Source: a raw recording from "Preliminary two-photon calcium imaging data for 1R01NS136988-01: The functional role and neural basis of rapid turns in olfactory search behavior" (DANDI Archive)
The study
The authors image GLNO neurons, which carry self-motion information through the paired noduli to the EPG compass neurons of the fly central complex. They ask how mechanosensation contributes to estimating self-rotation during rapid flight turns (saccades).

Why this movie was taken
It is one of many sessions, across flies, with mechanical or visual stimulation simulating rotation at different speeds; this one is mechanosensory. The fly is a tethered, flying 3-day-old female Drosophila (sub-09; UAS-GCaMP7f; UAS-tdTomato x R76E11-Gal4). The two noduli lie one above the other; which is the fly's left is not stated. Left panel: GCaMP7f, brighter with calcium. Right panel: tdTomato, an activity-independent reference, same field. Channels were assigned from their dynamics because the file's labels appear swapped. The clip is a 59.69 s excerpt, 157 frames about 0.38 s apart, each averaging 6 raw frames, so faster changes are blurred. Background subtracted, smoothed, enlarged 4x, fixed contrast set separately per panel; motion and bleaching not corrected for this clip. Stimulus times, wing movements and scale are not available. The excerpt was not chosen for its content and may be uneventful.

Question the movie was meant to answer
Does GLNO calcium in each nodulus change during mechanosensory stimulation in flight, and if so, when and on which side?

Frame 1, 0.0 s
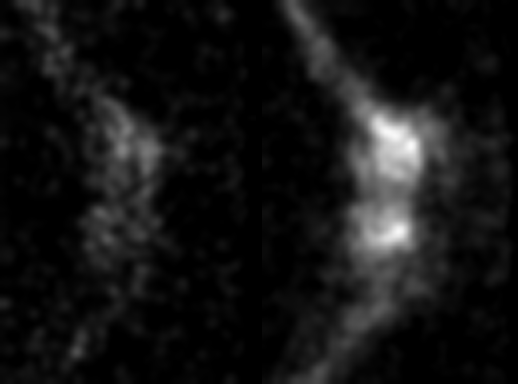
GLNO neurons bring self-motion signals from the gall and lateral accessory lobe into the noduli, a paired neuropil of the central complex. Known wiring has them contacting PEN neurons there, which can rotate the heading signal held by the EPG compass neurons. Because each nodulus is fed by its own side's pathway, a turn could appear as opposite calcium changes in the two. Here, mechanical stimulation simulates rotation; the halteres and antennae are likely sensors, though this movie cannot identify them. GCaMP7f reports calcium in the GLNO processes, an indirect measure of their activity.

The tdTomato reference shows two compact arbors, the upper and lower noduli, each joined by a neurite bundle running outward, probably toward the lateral accessory lobe of its side. GCaMP7f is dim and patchy through both arbors and faint along the bundles, consistent with low calcium, although GCaMP7f is naturally dim at rest and one frame gives no baseline. The upper nodulus is slightly brighter, but its tdTomato is also stronger, so more labelled membrane or better focus could explain the difference. No side-specific activity can be claimed yet; a GCaMP7f change without a matching tdTomato change would be the evidence to look for.

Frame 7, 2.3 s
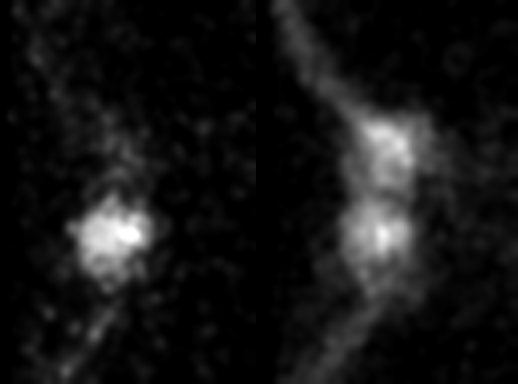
The GLNO arbor in the lower nodulus has become active while its partner has not. GCaMP7f stays low in both noduli through 1.5 s, rises across the lower arbor at 1.9 s, and is far brighter by 2.3 s. In tdTomato, the lower nodulus changes only slightly in shape and brightness, as a small shift of the brain would produce, so most of the rise must be calcium. The upper nodulus has dropped below its own starting level: its GCaMP7f falls by about a third, its tdTomato by less than a tenth. Its calcium has probably fallen too, through inhibition or the loss of a weak resting drive.

Increased firing, opening voltage-gated calcium channels throughout the terminals, probably drives the lower rise, and a fainter streak along the lower bundle fits activity in the same neurons. Growth over two frames suggests sustained drive, though the indicator also accumulates signal. Such opposed input could push the heading signal in one direction through PEN neurons. Without stimulus or wing records, imposed rotation and a self-generated turn remain equally possible.

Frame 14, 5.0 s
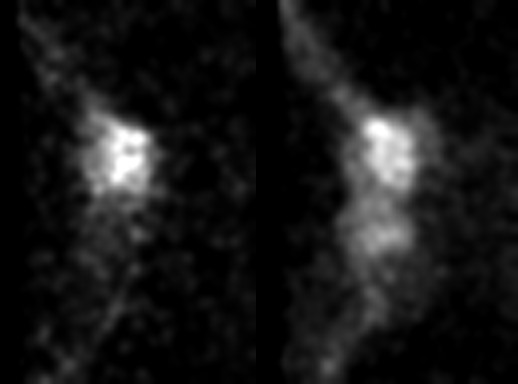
GLNO activity has switched sides: the lower nodulus has quietened and the upper one has become active. GCaMP7f stays high in the lower arbor through 3.1 s, then falls from 3.8 s. It is clearly dimmer at 4.2 s, before the upper arbor rises. Both are intermediate at 4.6 s, and by 5.0 s the upper arbor and the adjoining part of its bundle are bright while the lower is near its earlier dim level.

tdTomato shifts the same way but far less, through brain movement or GCaMP7f bleed-through, a possibility that also applies to the rise at 2.3 s. Neither would explain most of this reversal.

The alternation fits opponent, direction-tuned inputs to the two GLNO populations, probably as the simulated or self-generated rotation reversed. Mutual inhibition could sharpen it, but the lower arbor's earlier fall suggests its drive waned first. The 4.6 s overlap need not mean co-activation, since GCaMP7f outlasts firing and each frame averages time. The PEN heading drive would then reverse too.

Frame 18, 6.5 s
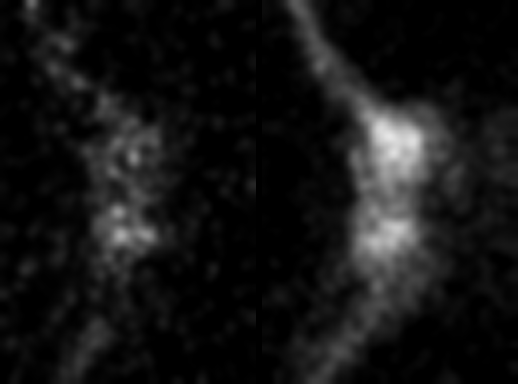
The GLNO neurons feeding the upper nodulus have lost most of their drive, and neither side now dominates. GCaMP7f stays high in the upper arbor through 5.4 s, drops clearly by 5.7 s, lingers in patches at 6.1 s and is near its early dim level by 6.5 s. tdTomato still fills that arbor and dims only slightly, so the arbor has not left focus and the fall is mostly calcium.

Firing probably slowed around 5.4 to 5.7 s, after which pumps and exchangers cleared the calcium. GCaMP7f's own decay stretches this decline, so firing may have ended sooner than the signal suggests.

The lower arbor brightens by about half between 6.1 and 6.5 s while its tdTomato does not change, so a small calcium rise there is likely, though one frame cannot show whether it will last. As in the previous switch, the active side fades before its partner clearly rises, which favours waning input over suppression by the other side. Any one-sided push on PEN neurons should be weakening.

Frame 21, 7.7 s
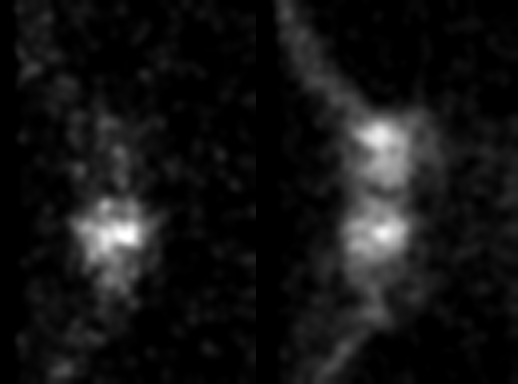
The GLNO neurons feeding the lower nodulus are strongly driven again, completing a lower-upper-lower alternation. Both arbors first show only small, brief rises: the lower one's brightening of 6.5 s subsides at 6.9 s as the upper gains a similar amount, neither with a tdTomato gain, so weak inputs to one side and then the other are likely. GCaMP7f then rises in part of the lower arbor at 7.3 s and fills it by 7.7 s, whereas its tdTomato gains only a small bright spot, too little to explain the rise.

The upper arbor is at its faintest as the lower peaks, as at 2.3 s. It is about a third below its level at the start, with tdTomato down only about a tenth, so inhibition or loss of a resting drive is plausible. Its large earlier signal had already gone, however, so the lower side did not end that episode.

The two lower onsets fall about 5.4 s apart, which would suit a back-and-forth rotation stimulus, but one repeat cannot establish a rhythm or exclude spontaneous turns. Any PEN-mediated heading push should have reversed again.

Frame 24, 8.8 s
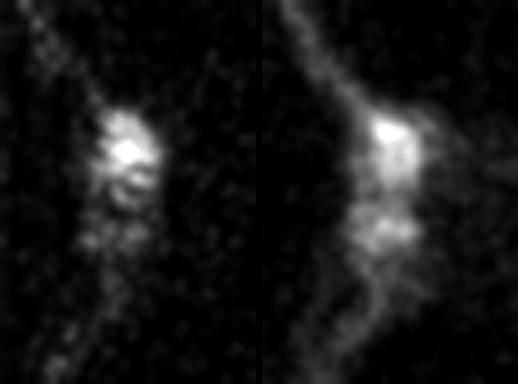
The GLNO neurons have reversed sides again, handing activity from the lower nodulus to the upper within about two frames. GCaMP7f stays high in the lower arbor at 8.0 s, with its bundle faintly visible. By 8.4 s both arbors are intermediate, and by 8.8 s the upper is very bright and the lower has only dim patches. The upper tdTomato also strengthens, so movement or bleed-through may contribute, but it was already well labelled while GCaMP7f was nearly absent, so calcium must have risen.

This time no quiet gap separates the two sides: the lower falls as the upper rises. That weakens my earlier case against mutual inhibition, although a quick reversal of two direction-tuned inputs would look the same at this frame rate.

The upper onsets fall about 3.8 s apart, against 5.4 s for the lower, and this lower episode was shorter. A simple fixed rhythm is therefore less likely, leaving variable stimulation or self-generated turns. PEN neurons would probably receive the opposite push again.

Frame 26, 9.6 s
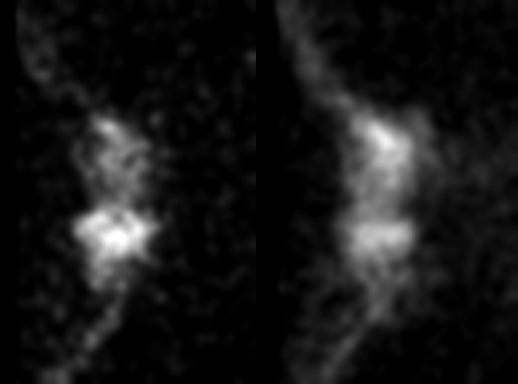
The GLNO neurons have switched sides again, and this is the most abrupt handover so far. GCaMP7f stays high in the upper nodulus through 9.2 s with the lower still dim; one frame later the whole lower arbor is bright, its bundle stands out more clearly, and the upper keeps only a modest signal.

The brain also moved: the upper tdTomato dims and changes shape, so part of that GCaMP7f fall is optical. The lower tdTomato forms a bright band but strengthens far less than GCaMP7f, so calcium must have risen there. The upper remnant may be calcium and indicator still clearing rather than continued firing.

With no quiet gap for a second time, a fast reversal of direction-tuned input or mutual inhibition both remain possible. Lower onsets are now about 5.4 and then 2.3 s apart, further against a fixed rhythm. The accompanying movement could reflect a turn or an imposed stimulus, but could equally be incidental.

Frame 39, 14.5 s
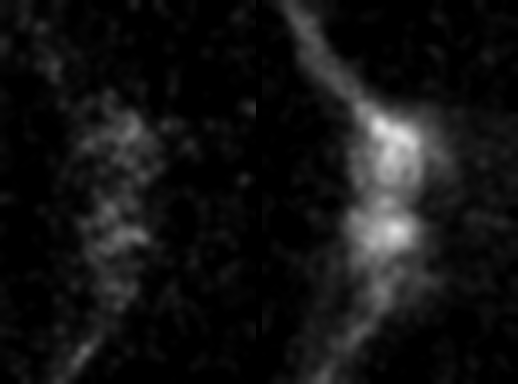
The GLNO neurons have broken their alternation: the lower nodulus is driven twice in succession, with no sign of an upper episode between. GCaMP7f in the lower arbor falls by 10.3 s and is low in both noduli at 11.1 s. It then surges on the lower side by 12.2 s, stays high at 13.0 s, fades at 13.8 s and is low again by 14.5 s. The lower tdTomato develops a bright spot at 12.2 s but is still strong at 14.5 s, when GCaMP7f has collapsed, so calcium accounts for most of the rise and fall.

One side falling quiet therefore does not release the other, which argues against a rebound-driven oscillator between the two. Inhibition during activity remains possible: the upper arbor stays very dim through the second episode although its tdTomato is well preserved. Repeated input favouring one rotation direction, imposed or self-generated, is the simplest explanation, and PEN neurons would probably receive two pushes in the same direction.

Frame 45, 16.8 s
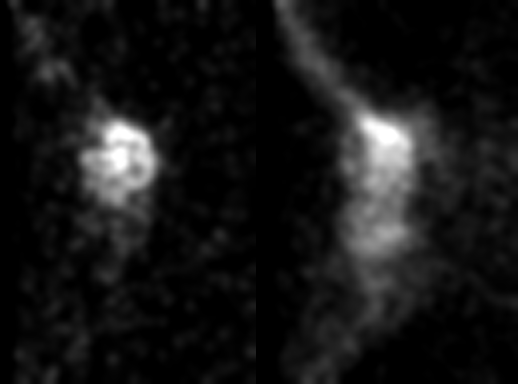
The GLNO neurons feeding the upper nodulus are strongly driven again, after a pause in which neither side was active. GCaMP7f falls a little further in both arbors to a low around 15.3 s, probably as residual calcium clears, and stays low through 16.1 s. The upper arbor then fills by 16.5 s and is brighter still at 16.8 s. Its tdTomato barely changes at the onset, making this one of the clearest calcium rises so far; some later brightening near the bundle entry may reflect movement or bleed-through.

Because the lower side had already been quiet for nearly 2 s, the upper onset points to fresh excitatory input, probably signalling rotation in the opposite direction, rather than release from the partner's inhibition. The lower arbor stays near its quiet level, so active suppression is not evident, though such dim GCaMP7f could hide a decrease. About 8 s separate this onset from the last upper one, further evidence of irregular drive, and PEN neurons would probably receive the opposite push.

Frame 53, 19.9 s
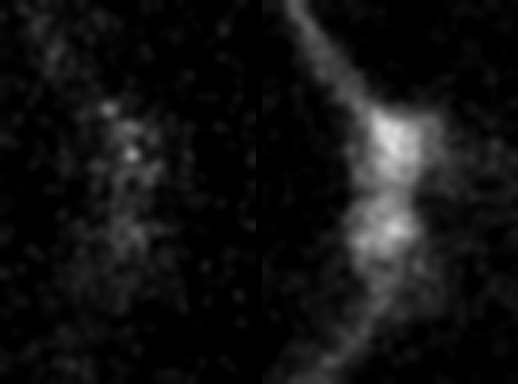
The GLNO neurons feeding the upper nodulus have lost their drive after their longest active episode so far, and the lower side has not taken over. GCaMP7f stays high in the upper arbor through 17.2 s, falls to an intermediate level by 18.0 s, partly recovers at 18.4 to 18.7 s, then fades at 19.5 s and is near its quiet level by 19.9 s. The upper tdTomato remains strong throughout, so the overall decline is mostly calcium clearing.

The partial recovery lasts two frames without a matching tdTomato gain, so a second, weaker burst of input in the same direction is plausible, although the brain shifts slightly then and could contribute. PEN neurons would probably receive a prolonged push that wanes unevenly.

The lower arbor stays dim even as its tdTomato strengthens toward 19.9 s, which weakens movement or bleed-through as an explanation for its earlier surges. Its silence as the upper side fades again argues against rebound.

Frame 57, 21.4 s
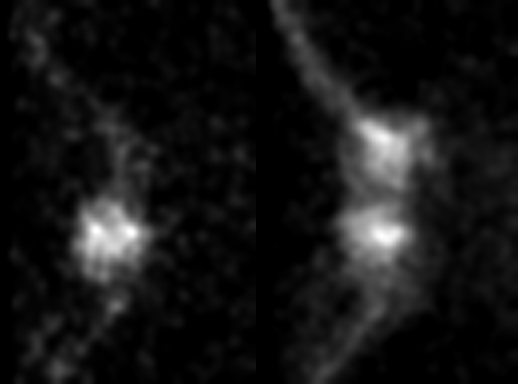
The GLNO neurons feeding the lower nodulus are strongly driven again, their first episode in about 9 s. Both arbors stay quiet at 20.3 s, then GCaMP7f rises modestly across the upper arbor at 20.7 s without a tdTomato gain. By 21.0 s the lower arbor is bright; at 21.4 s it is filled, with its bundle faintly visible, while the upper has faded.

The lower tdTomato is little changed at 21.0 s and gains a bright spot only at 21.4 s, so calcium explains the onset. The whole brain shifts slightly as the lower side activates, which might accompany a turn or a stimulus, but could be incidental.

The small upper rise may be a brief, weak input just before direction reversed, though a single frame is thin evidence. A strong lower response after so weak an upper one fits fresh direction-tuned drive better than rebound. PEN neurons would probably receive the opposite push.

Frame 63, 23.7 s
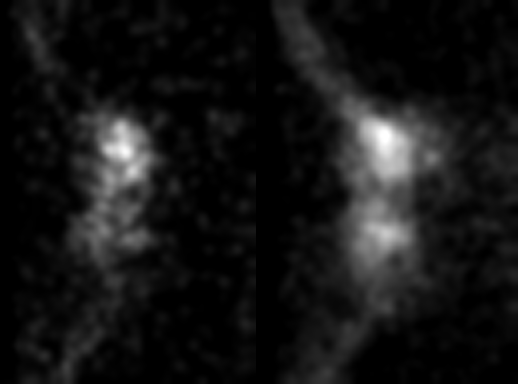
The GLNO neurons feeding the lower nodulus have held their drive for about 2 s, among their longest episodes so far, before activity passed to the upper side. GCaMP7f stays high in the lower arbor through 22.6 s, weakens at 23.0 and 23.3 s, and drops to dim patches at 23.7 s as the upper arbor lights up.

A plateau this long probably needs continued or repeated firing, since GCaMP7f's decay after one brief burst should be visible sooner. Free-flight saccades typically last about 0.1 s, so one such turn fits poorly; prolonged rotation-like stimulation or several turns in one direction fit better.

The lower side weakens while its tdTomato is largely preserved and the upper is still dim, again suggesting waning input first, although mutual inhibition could have sharpened the final step. At 23.7 s tdTomato strengthens slightly in the upper arbor and fades in the lower, so movement contributes, but much less than calcium. PEN neurons would probably now receive the opposite push.

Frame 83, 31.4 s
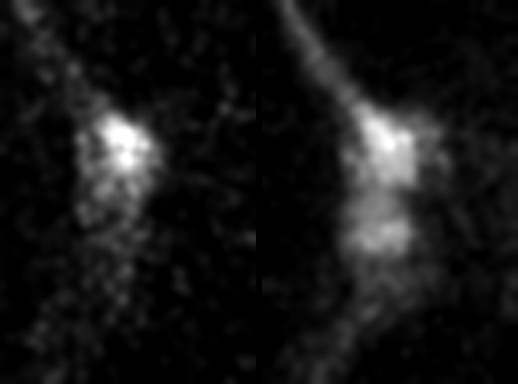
GLNO activity has changed sides four times in under 8 s, with episodes of unequal strength. The upper arbor peaks at 24.1 s and fades by 25.3 s. A brief lower burst follows at 25.6 to 26.0 s, GCaMP7f nearly tripling while its tdTomato gains about a tenth, so calcium explains most of it. The upper side is then active again from 26.4 to 27.9 s, at a moderate and uneven level that suggests repeated small bursts whose calcium overlaps.

A stronger lower episode runs from 28.7 to 29.5 s and is fading at 29.8 s. The upper arbor is already rising at 30.2 s, with the lower almost quiet, and is very bright from 31.0 to 31.4 s. Its tdTomato strengthens too, so movement or bleed-through adds something, but far less than calcium.

The short lower burst reaches only about three quarters of the later one's peak, so responses may be graded, perhaps with rotation speed, but no stimulus record can test that. At each switch the active side is falling as its partner rises, which fits direction-tuned input that reverses or mutual inhibition. PEN neurons probably received pushes of alternating direction and unequal strength.

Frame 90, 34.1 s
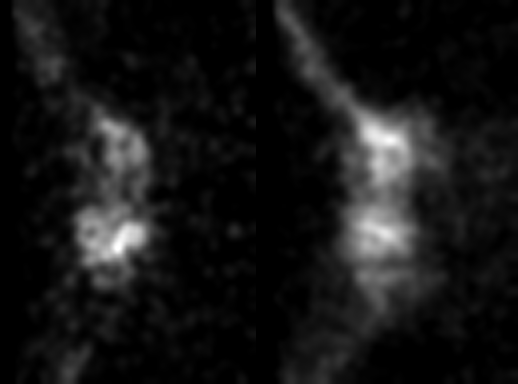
The GLNO neurons feeding the upper nodulus have been driven twice in succession, then activity jumped to the lower side. GCaMP7f stays high in the upper arbor through 31.8 s, weakens at 32.1 s and is low in both noduli at 32.9 s. It rises again in the upper arbor at 33.3 and 33.7 s with no matching tdTomato gain, so calcium explains the second rise.

This mirrors the earlier repeated lower episodes. The lower arbor is quiet at 32.9 s, when calcium from an unseen burst should still linger, so separate inputs in the same direction fit better than rebound.

By 34.1 s the lower arbor is bright and the upper only moderate, probably clearing. The lower tdTomato brightens and becomes banded, so movement contributes, but that arbor was well labelled at 32.9 s with little GCaMP7f. Without a quiet gap, fast direction reversal and mutual inhibition both remain possible; PEN neurons would probably receive two like pushes, then an opposite one.

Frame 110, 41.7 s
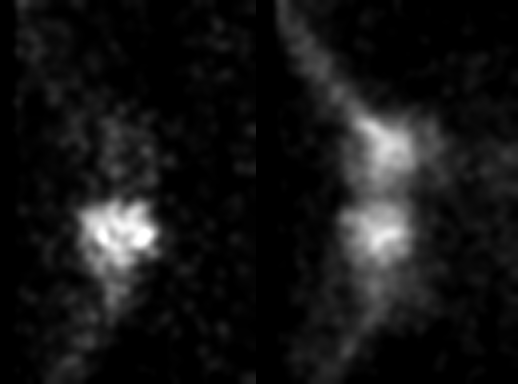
The GLNO neurons feeding the lower nodulus have been driven three times, with only weak upper signals between. GCaMP7f stays raised in the lower arbor for about 3 s, to 36.7 s, with the lower bundle standing out at 35.2 and 36.7 s, so calcium was probably raised along the neurites as well as in the terminals. A one-frame dip at 34.8 s and the peak at 36.3 s suggest sustained but uneven, or repeated, firing.

By 37.5 s the lower arbor has collapsed and the upper is modestly raised, perhaps by a weak opposite input; its tdTomato strengthens less. A second, shorter lower burst appears at 38.3 s, reaches about two thirds of the earlier peak and fades by 39.4 s. The upper shows another slight rise at 39.8 s. The lower is beginning to rise at 40.6 s, surges at 40.9 s and is brightest at 41.7 s. Its tdTomato gains only about a tenth at that surge, so most of the rise is calcium.

The weak upper signals are small beside the lower bursts that follow, which fits fresh direction-tuned drive better than rebound. PEN neurons would probably receive three pushes in one direction, with at most slight opposite ones between.

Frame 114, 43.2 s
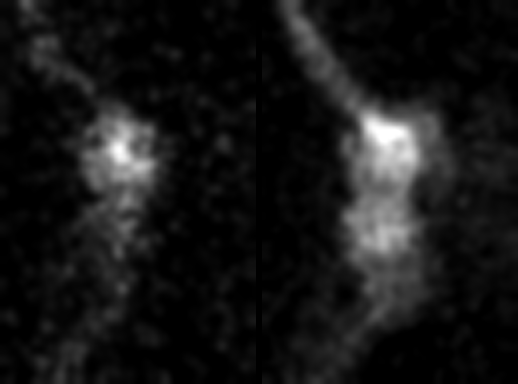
The GLNO neurons feeding the lower nodulus have held their drive for just over a second and then lost it, and those feeding the upper one have become active. GCaMP7f in the lower arbor has been high since 40.9 s, peaks near 41.7 s, is still strong at 42.1 s, then falls through 42.5 s and is dim by 42.9 s. Its tdTomato stays strong until at least 42.5 s, so calcium clearance explains most of the decline.

A plateau this long fits continued or repeated firing better than one short burst, though it is shorter than the roughly 3 s lower episode that ended near 37 s. The fall itself takes under a second, so firing probably stopped around 42.1 s.

The upper arbor stays faint while the lower fades, shows only patches at 42.9 s, then fills at 43.2 s with its bundle visible. Its tdTomato also brightens, mainly near the bundle entry, so movement or bleed-through contributes, but the arbor was well labelled earlier with little GCaMP7f. This order favours waning input over suppression by the upper side, although rebound remains possible. PEN neurons would probably now receive the opposite push.

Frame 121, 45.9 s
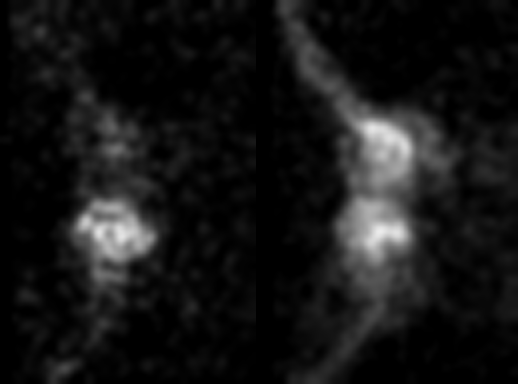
The GLNO neurons feeding the upper nodulus have held their drive for well over a second and then lost it, and those feeding the lower one have taken over. GCaMP7f stays high across the upper arbor from 43.2 through 44.8 s, is much weaker by 45.2 s and patchy at 45.5 s. The plateau suggests continued or repeated firing, as in the lower episode before it.

The lower arbor is still dim at 45.2 s, reaches an intermediate level at 45.5 s and is filled by 45.9 s. Its tdTomato already has a bright spot at 45.2 s, which softens at 45.5 s as GCaMP7f climbs, so movement cannot explain the onset. The brain does shift at 45.9 s, when the upper tdTomato changes shape, and may add to the final contrast.

The upper side again weakens first, favouring waning input before direction reversed, although release from inhibition would give the same order. PEN neurons would probably now receive the opposite push.

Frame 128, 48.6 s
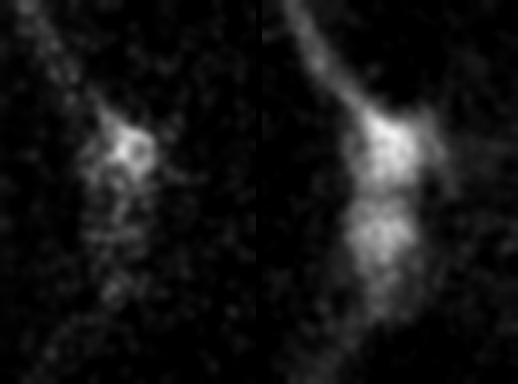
The GLNO neurons feeding the lower nodulus have lost their drive, and those feeding the upper one are becoming active. GCaMP7f stays high in the lower arbor through 46.7 s, is much weaker by 47.4 s and only dim and patchy at 47.8 and 48.2 s. The lower tdTomato remains well preserved over that decline, so it is mostly calcium clearance, probably after firing stopped around 46.7 to 47.4 s; the indicator's own decay would account for some of the tail.

The upper arbor is faint until a modest rise at 48.2 s, then brightens at 48.6 s, most strongly near the bundle entry, with the bundle itself more visible. Its tdTomato is also densest there and strengthens slightly, so this pattern need not mean that only some terminals are recruited.

The lower side had largely faded about 0.8 s before the clear upper rise, again favouring waning input followed by fresh opposite drive, although slow rebound remains possible. PEN neurons would probably now receive the opposite push.

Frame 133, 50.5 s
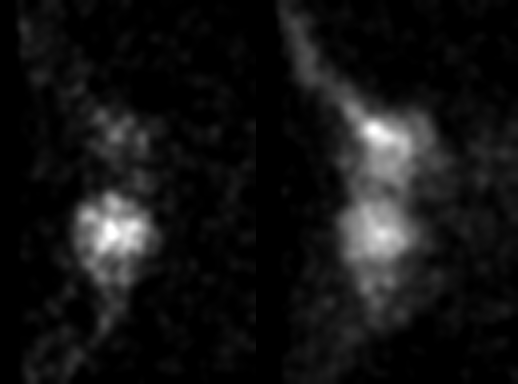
The GLNO neurons feeding the upper nodulus have held a moderate drive for about a second, then activity has passed to the lower side. GCaMP7f spreads from near the bundle entry across the whole upper arbor by 49.0 to 49.4 s while its tdTomato keeps nearly the same shape. The entry-weighted start therefore probably reflects a weak early rise showing first where labelled membrane is densest, although uneven terminal recruitment is not excluded.

The upper signal weakens slightly at 49.7 s and clearly by 50.1 s, when the lower arbor is only modestly raised. By 50.5 s the lower arbor is filled and its bundle stands out. The lower tdTomato was already strong from 49.0 s and mainly changes shape, so calcium explains most of that surge.

The upper decline starting first again suits waning input before a reversal, but the overlap at 50.1 s leaves mutual inhibition possible. PEN neurons would probably now receive the opposite push.

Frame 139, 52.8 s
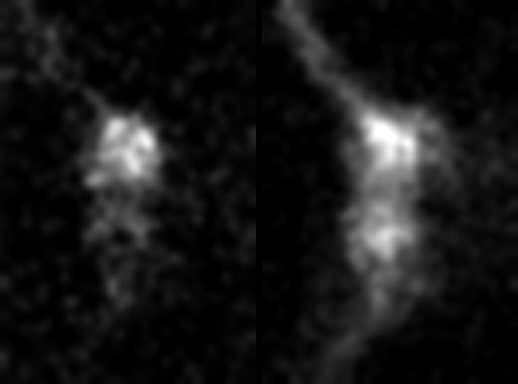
The GLNO neurons feeding the lower nodulus have lost their drive gradually, and those feeding the upper one have then become active within a frame. GCaMP7f in the lower arbor is highest at 50.5 to 50.9 s, steps down through 51.3, 51.7 and 52.0 s, and is low by 52.4 s. Its tdTomato stays well preserved, so the decline is mostly calcium.

This fall takes about 1.5 s, whereas the same arbor lost most of its signal in about 0.8 s before 8.8 s. Indicator decay alone therefore probably does not set the pace; firing may have tapered, as it could if a rotation slowed, though the larger calcium load may also clear slowly.

The upper arbor is at most slightly raised at 52.4 s, then fills by 52.8 s. Its tdTomato strengthens only a little, mainly near the bundle entry, too little to explain the surge. The lower side's long prior decline favours waning input, then fresh opposite drive, although rebound remains possible. PEN neurons would probably now receive the opposite push.

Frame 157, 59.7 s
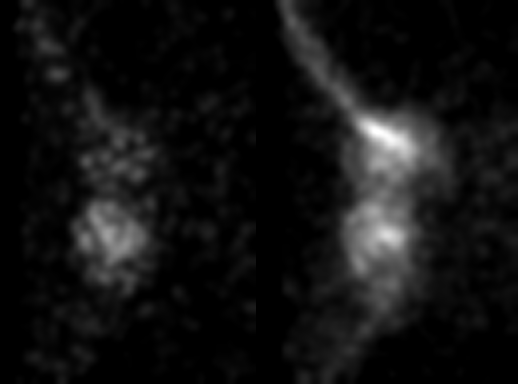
The GLNO neurons feeding the upper nodulus have been driven twice in succession, and activity is now rising on the lower side. GCaMP7f in the upper arbor fades by 54.0 s and is low in both noduli from 54.3 to 55.5 s, with no lower burst between. It is very bright again at 56.2 s, stays high through 57.8 s, then drops by 58.5 s and is near its quiet level by 59.3 s. The upper tdTomato is strong at 55.1 s and gains little by 56.2 s, so most of the second rise is calcium. A fresh input in the same direction fits best, and the plateau suggests sustained or repeated firing.

At 59.7 s the lower arbor is moderately bright and still climbing from its quiet level at 58.9 s. Its tdTomato was already strong and does not gain, so calcium is rising, but the clip ends before any peak, and the strength of this episode is unknown.

Across the excerpt, GLNO calcium does change in both noduli, mostly one side at a time and irregularly. That fits opponent, direction-tuned rotation input to PEN neurons, but without stimulus or wing records it cannot be assigned to mechanosensation.

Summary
GLNO neurons carry self-motion signals into the paired noduli, where known wiring connects them to PEN neurons that can rotate the EPG heading signal. Both GLNO arbors start with low GCaMP7f (0.0 s). The lower then becomes active at 1.9 to 2.3 s, the upper by 5.0 s, the lower at 7.7 s, the upper at 8.8 s and the lower at 9.6 s. Alternation breaks when the lower is driven again at 11.9 s. After a quiet period, the upper is active from 16.5 s and the lower from 21.0 s, with irregular switching afterwards: about a dozen episodes on each side in all, including brief lower bursts at 25.6 and 38.3 s, a long one from 34.1 to 36.7 s and another from 40.9 s. The upper activates again by 56.2 s; the lower is just rising when the clip ends at 59.7 s. tdTomato keeps both arbors visible and changes much less, so most of these swings are calcium. This fits opponent, direction-tuned input, which would probably push PEN neurons in alternating directions, but PEN and EPG activity was not imaged.

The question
This movie answers the question partly. It shows clearly that GLNO calcium changes in each nodulus, mostly one side at a time: the upper dominates at 8.8 and 43.2 s, the lower at 21.4 and 41.7 s, against low signal on both sides at 0.0 s. While the lower is active, the upper also falls about a third below its starting level, with tdTomato down only about a tenth, so the opposition probably includes a real decrease. The whole brain shifts slightly with many episodes, most consistently the lower ones, which could reflect turns or the stimulus; movement or bleed-through may alter amplitudes, but cannot explain the repeated reversals. The movie does not show that mechanosensory stimulation causes them. The episodes follow no clear fixed rhythm, and a fly recorded with visual yaw motion also shows irregular, opposed swings. Without stimulus times or wing records, imposed rotation, self-generated turns and spontaneous activity all remain possible. "Upper" and "lower" also cannot be assigned to the fly's left and right.

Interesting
1. One side can activate twice with no partner episode between (lower at 9.6 and 11.9 s; upper at 31.4 and 33.3 s, and at 52.8 and 56.2 s). This suggests independent drive rather than an obligatory two-sided oscillator. Moderately sure; only weak or very brief partner firing could have been missed. Test with faster imaging while silencing one side's GLNO neurons.

2. Episodes vary in strength and duration: the lower side stays active for about 3 s to 36.7 s, but its burst at 38.3 s lasts under 1 s and is about two thirds as strong. GLNO activity might encode rotation speed or duration. Sure that calcium varies, unsure of the meaning. Test with graded rotation stimuli, wing tracking and motion-corrected GCaMP7f/tdTomato ratios.

3. The active side usually falls well below its peak before its partner rises strongly (as near 42.9 and 52.4 s), but not always (8.4 and 9.6 s). Waning input may dominate, with mutual inhibition sharpening fast switches. Low confidence, because GCaMP7f blurs firing. Test with electrophysiology or voltage imaging while activating one side and blocking candidate inhibitory receptors.

